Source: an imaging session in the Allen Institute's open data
# A changing cast at the top of visual cortex, and what happens when the mouse dozes

The shallowest excitatory neurons of mouse visual cortex look unresponsive if they are asked only one question. In this session, gratings that filled the screen drew a tuned response from just one cell in five. Yet 87% of the cells answered at least one of five kinds of stimulus. Each kind called up its own small cast, and the same cast returned when the stimulus did, up to 44 minutes later. One more group waited almost silently for the whole hour and came on when the screen apparently went dark.

The mouse added an experiment of her own. She twice sank into long spells of drowsiness. During the second, the cells lost track of a film for seconds at a time, although her eye stayed open. Arousal had little say in which cells belonged to a stimulus, but a large say in whether they answered.

## The tissue and the hour

Primary visual cortex receives the retina's signals through the thalamus. The pyramidal cells of layer 2 lie at the top of this circuit, just beneath a layer of fibres that carries input from other cortical areas and from the thalamus. They send their output on to other parts of cortex. Earlier work in anaesthetised mice found that only about half of such shallow cells respond to gratings, against nearly all cells in layer 4 (O'Herron et al., 2020).

The mouse was a three-month-old female whose excitatory neurons made the calcium indicator GCaMP6s, which brightens when a cell fires. A two-photon microscope sampled six planes, nominally 50 to 130 micrometres deep, about six times a second. Many cells appeared in more than one plane. Counted once each, they numbered 433. A cell is called "active" here when its fluorescence stands well clear of its noise, which probably takes a burst of spikes. On average 2.9% of cells were active at any moment.

The mouse was head-fixed, free to run, and had no task. She saw drifting gratings that filled the screen, the same gratings in a 30-degree patch aimed at the cells' receptive fields, scattered light and dark spots, flashed photographs and a repeating two-minute film. Each kind came in two blocks, with twelve photographs in the first and 118 in the second, and there were five minutes of plain grey. Tuned responses beyond chance appeared in 21% of cells for full-screen gratings, 24% for the patch, 15% for spots, 27% for photographs and 65% for the film, which had the most screen time. One cell passed for all five. Silent cells are easily overlooked, so these shares are probably generous.

She ran for 26% of the session. Pupil width is given below as a percentage of its width during running. For 31% of the session it was under 55%. Her lids were then about a third less open than when she ran, her gaze drifted slowly, and rapid eye movements fell from 4.9 to 0.4 a minute. I call this state drowsy and the rest alert. Without electrical recordings, it cannot be told apart from light sleep.

## Each stimulus draws its own cast

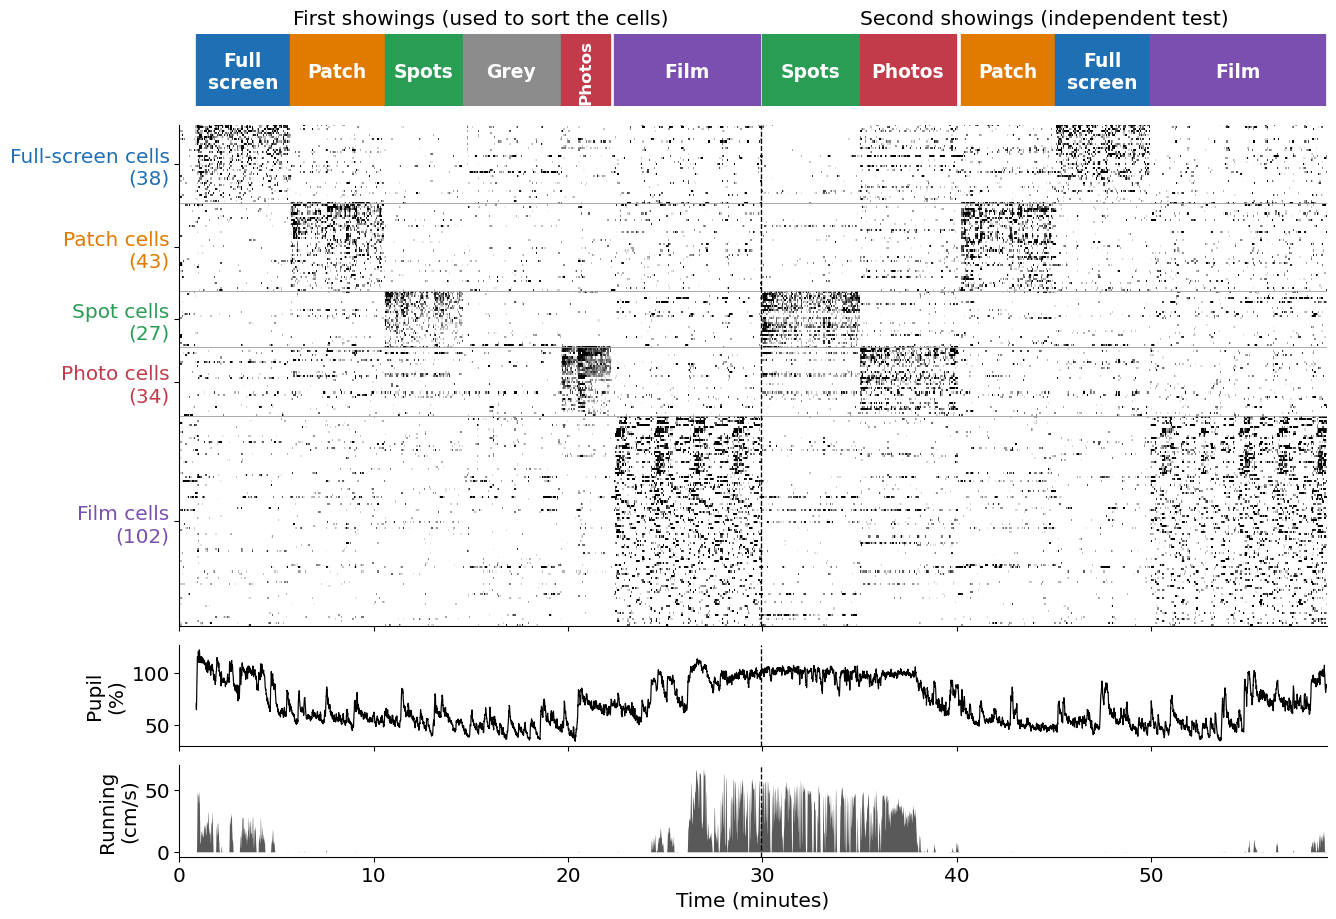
Each row above is one of the 244 cells that were active for more than 5% of some first showing, grouped by the stimulus that drove it most. Dark marks are activity. The right half of the figure played no part in the sorting, yet 82% of the cells favoured the same stimulus again, where chance would give 25%. In the second showings each cast was active 10–20% of the time during its own stimulus and 0.6–5% during the others.

A cell's activity under one stimulus said almost nothing about its activity under another. Across cells, the correlation between two showings of the same kind averaged 0.78. Between different kinds it averaged −0.02. Of the busiest tenth of cells in one block, 43 in all, about 29 were among the busiest when that kind returned. Only 4 were among the busiest for another kind, which is the overlap of two random draws. Even the two natural stimuli, photographs and film, used different cells. Photographs and spots, both flashed about three times a second, showed some kinship when weaker signals were counted.

Behaviour does not explain the casts. The spot cells first appeared in a motionless mouse and returned in a running one, and the full-screen cells did the reverse. The casts were mixed together across the field and through the depth of the volume.

They should not be mistaken for five cell types. The first and second minutes of the film also recruited largely different cells, with a correlation of 0.14, against 0.92 for the same minute shown again. The likeliest mechanism is a high threshold. Each cell fires strongly only for a narrow combination of pattern, size and timing, so any sufficiently different stimulus picks a fresh sample. How many cells count as "responsive" then depends largely on how varied the test is.

## Enlarging a grating changes who answers

The two grating stimuli differed only in extent, and their second showings came back to back in a still mouse with the same average pupil size. The 77 cells that the patch had earlier driven strongly gave only 20% as much response when their favourite grating filled the screen. Four in five lost more than half. The population as a whole responded 1.8 times more to the patch than to the far larger stimulus.

This is surround suppression, which other work attributes partly to somatostatin-expressing inhibitory neurons that pool activity over a wide area (Adesnik et al., 2012). Less expected was the size of the opposite group. Of 161 cells tuned to either stimulus, 69 responded at least twice as much to the patch, but 54 responded at least twice as much to the full screen. Cells that the full screen had earlier driven strongly kept only 41% of their response with the patch.

The patch could simply have missed their receptive fields. Against this, preference for the patch was unrelated to a cell's place in the local map of visual space, and the full-screen preference held on both sides of the eye's range. Individual fields can stray from the map, however, so a miss is not excluded. My guess is that these cells need excitation from distant cortex, or are released when their neighbours are suppressed.

## In a drowsy mouse, the film drops out

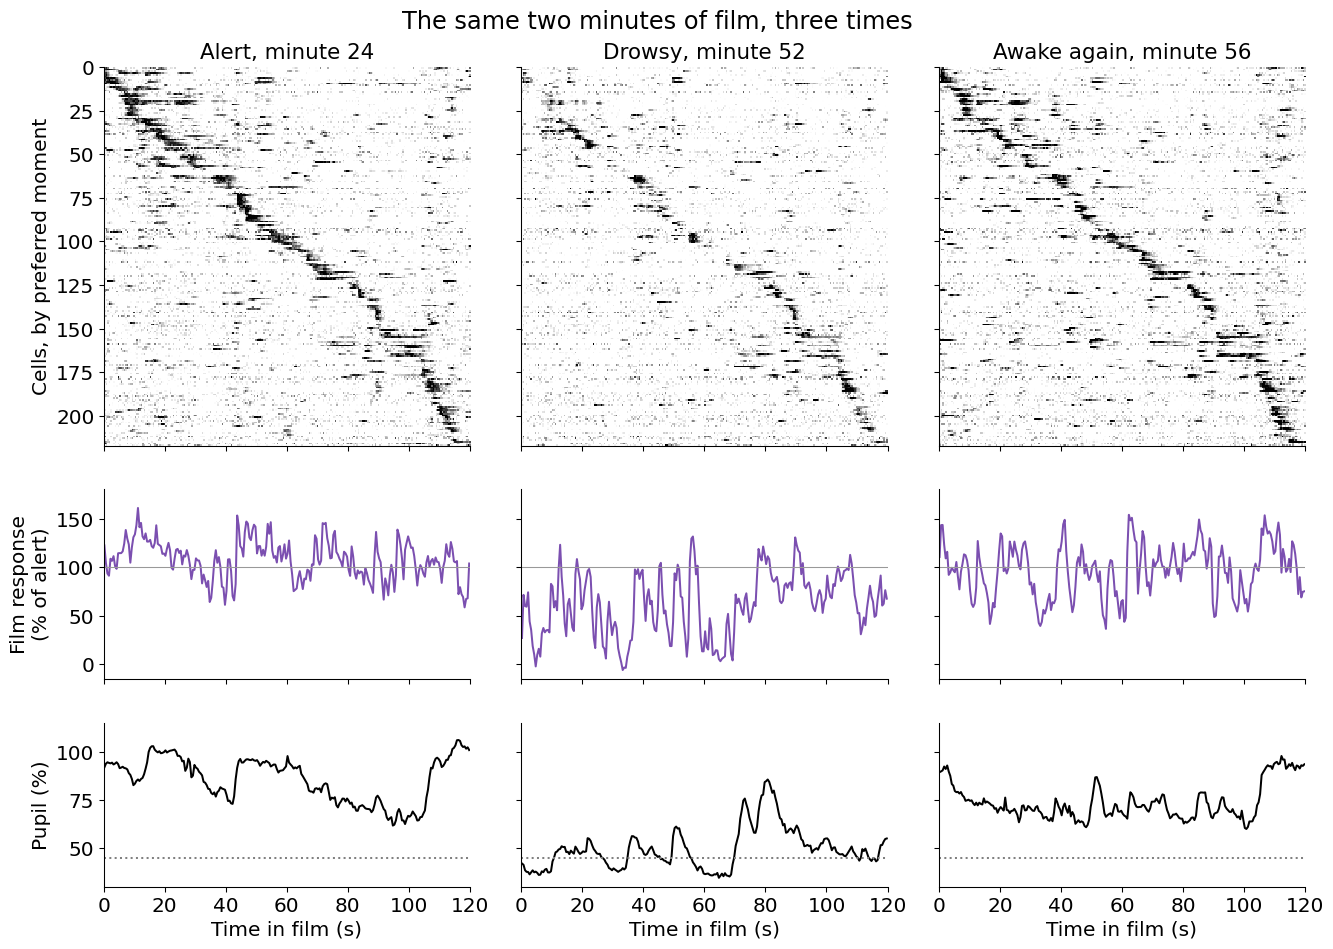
During the film, cells fired in a repeatable sequence, each at its own moment. The figure shows three passes, with cells ordered by their timing in other passes. The purple line measures how strongly the expected pattern was present, with the alert average set at 100%.

In the still but alert mouse, the pattern stood at 95%. It fell to 75% when the pupil was between 45 and 55%, and to 44% during the 77 seconds when the pupil was smaller still. The loss was widespread: 156 of the 158 cells due to fire at those moments fell short of their alert response.

The loss was also intermittent. Seven times, for 2 to 5 seconds, the pattern stayed below a quarter of its normal strength, and at times it vanished. In more than twelve minutes of alert viewing it dropped that low for a single half-second. The failures did not belong to particular scenes, since two successive drowsy passes waxed and waned at unrelated moments. Nor had the cells tired or the image degraded. Once the mouse roused, the pattern returned to 103%.

The eye is the obvious suspect. But when the alert mouse held her gaze in the same direction, the response was 97%. The pupil stayed visible throughout, and the lids were no lower at the smallest pupil sizes than in milder drowsiness. A small pupil does admit less light, and that may contribute. Yet as dropouts ended, the response climbed on average from about 10% to about 50% within a second, while the pupil moved only from 42% to 44%.

The tissue was not simply quiet. The neuropil, the mesh of axons and dendrites between cell bodies, showed rapid fluctuations 1.7 times as large as during alert viewing. Other work shows that visual thalamic neurons alternate between bursts and steady firing in step with the pupil (Crombie et al., 2024). Probably the thalamus and cortex were slipping for seconds into a sleep-like rhythm that passes on little of the scene. This session cannot say where along the pathway the signal was lost.

## Arousal scales most responses, especially those to spots

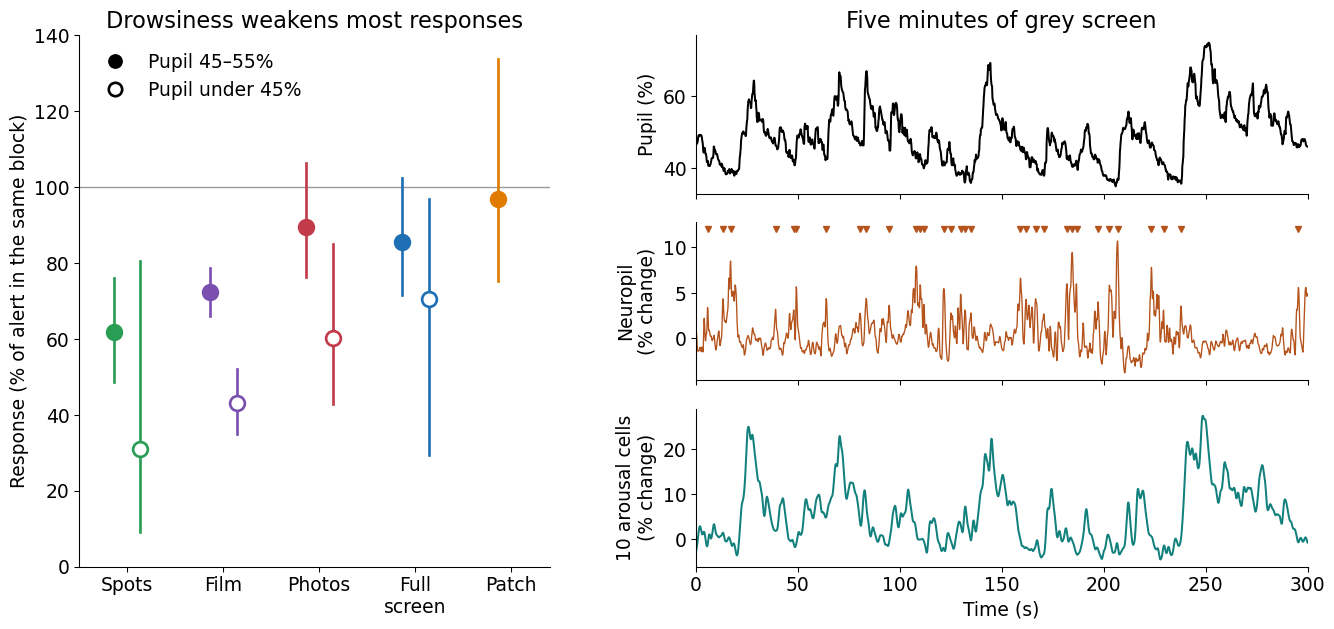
The left panel compares drowsy with alert moments in the same block; the bars are 95% intervals. With the pupil at 45–55%, responses to spots were 62% of their alert size and responses to the film, measured this way, 72%. Photographs kept 90%, full-screen gratings 85% and the patch 97%, none of them a certain loss. At the smallest pupil sizes, spot responses fell to 31% and photograph responses to 60%. Full-screen grating responses then fell to about 70%, though only a handful of trials caught that state.

Running pushed the other way. Against still moments in the same block, it multiplied responses by 1.6 for spots, 1.5 for photographs, about 1.2 for full-screen gratings and 1.1 for the film. Gaze also shifted with the mouse's state, which matters for small stimuli. With the eye in the same position, running multiplied spot responses by only 1.3, and drowsiness left 70% of the response to spots and 84% of that to the patch. The gaps between stimuli were therefore modest, and did not simply follow their size.

A threshold could explain why spots suffered more than gratings. A brief spot may barely bring a cell to firing, so a small loss of background excitation silences it, while two seconds of high-contrast grating leave a margin. Pupil dilation is known to track the activity of the fibres that bring noradrenaline and acetylcholine to cortex (Reimer et al., 2016), which could supply that background. Different cells answered each stimulus, however, so the sensitivity could belong to the cells themselves.

## A grey screen holds two kinds of activity

With nothing to see, and the mouse mostly drowsy, only 1.3% of cells were active at a time. Twenty-one cells supplied half of that activity, and 36% never became active in the five minutes. The mouse did not run, but her pupil repeatedly shrank and reopened, as the right side of the figure above shows.

When the pupil was small, the neuropil produced bursts lasting about 1.5 seconds, marked by triangles. Of 32 bursts, 24 fell in the third of the time with the smallest pupil and only one in the third with the largest. A typical burst recruited about ten cells, against two in a quiet moment. The membership kept changing, and 191 different cells took part.

When the pupil widened, the bursts stopped and ten of the busier cells came on. They were active 32% of the time at the largest pupil sizes and 4% at the smallest. Cells that followed the pupil in one half of the period did so in the other half too. The two kinds of activity nearly cancelled: 1.5% of all cells were active with a small pupil and 1.4% with a large one. A steady average hid a change from shared bursts to sustained firing in a few cells. Those few may be unusually sensitive to arousal transmitters or to input about small body movements.

Spontaneous activity bore only a faint imprint of vision. Pairs that were strongly coactive during stimuli had a correlation of 0.06 on grey, against 0.02 for unrelated pairs. Members of the five casts were no more likely than other cells to join a burst. Weak preferential wiring between similar cells would produce such a trace, but the bursts gave little sign of replaying what the mouse had seen.

## Responses fade within a block, but not across the hour

Each new block briefly recruited extra cells. In its first four seconds 5.3% were active, against 3.0% about half a minute later, and all ten blocks showed a decline. The opening photographs of the large set activated 10% of cells, while the same photographs in later passes activated 3–4%. The mouse also started to run at that opening, so arousal shares the credit with fast adaptation.

Over minutes, arousal could both mimic and mask adaptation. When twelve photographs cycled forty times, the response faded over the first twelve cycles as the pupil shrank. Then the mouse roused without running, and the response tripled within three cycles. It followed pupil width across the block, with a correlation of 0.73. The last ten cycles matched the first ten, but the pupil was by then much wider, 65% against 49%. At equal pupil size, the response fell by a fifth to a third over the block, probably because the cells or their inputs adapted to the repeated pictures.

No such loss built up over the hour. Alert film responses were equally strong in the two showings, about half an hour apart, and grating responses were about a fifth larger the second time.

## The cells follow movement and give little warning of it

Across 28 starts of running, the active fraction rose from 2.5% beforehand to 4.3% one to two seconds afterwards. In the half-second before the wheel first moved, average cell activity rose on 15 starts and fell on 13. The neuropil hinted at an earlier rise, and this slow indicator could miss a lead of a fraction of a second.

Rapid eye movements told the same story. Across 204 of them, activity rose only after the eye moved, even when the mouse was not running. Twenty-five cells distinguished the two directions of movement, where about four would by chance. The population revealed the direction correctly 71% of the time afterwards and 52% beforehand, which is no better than guessing. Other work shows that the pulvinar, a thalamic nucleus, sends this cortex a non-visual signal about the direction of eye movements (Miura and Scanziani, 2022). Here, the shift of the image on the retina is an equally good explanation.

## A last cast appears in the dark

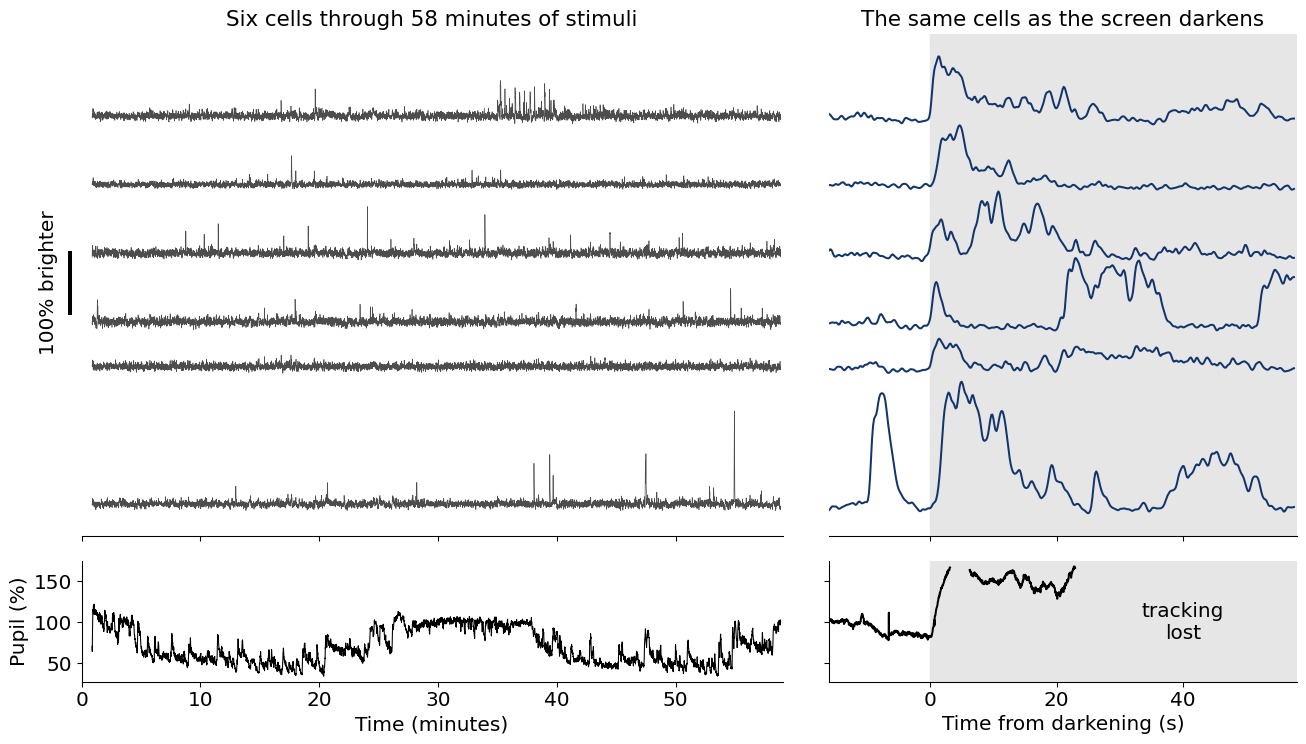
About eight seconds after the final film, the background light in the images dipped abruptly and the pupil opened from 85% to about 150%. The screen had almost certainly gone dark, although nothing logged it. Imaging continued for 57 seconds.

Eleven cells that had been active for just 0.8% of the protocol were now active 44% of the time, most of all in the first 20 seconds. Six are shown above. Their longest unbroken episodes typically lasted 16 seconds. Other stretches of the same length rarely brought out more than one such normally quiet cell, and at most six, when the large set of photographs began. Most of the eleven came on within a second and then followed separate time courses, which argues against stray light or a shift of focus. The population as a whole was no busier than usual, with 2.8% of cells active. Once again the membership had changed while the total stayed about the same.

This was a single event and its cells were picked afterwards, but it has some independent support. The same eleven cells were active 28% of the time during the first seven seconds of the recording, when a very wide pupil suggests that the screen was also dim. Other cells were then active 2.4% of the time. Running was not recorded at either moment, but earlier running did not recruit the eleven, so ordinary arousal is an unlikely cause. Blinks did not recruit them either.

My guess is that they receive sustained input from the retinal pathway that signals darkness, and that a screen of ordinary brightness keeps them below threshold. A faint pattern left on the dim screen could also have driven them. Either way, these cells could fire hard and long, and 58 minutes of standard stimuli had given little hint of it. Some of the other quiet cells of layer 2 may likewise be waiting for a condition that nobody presented.

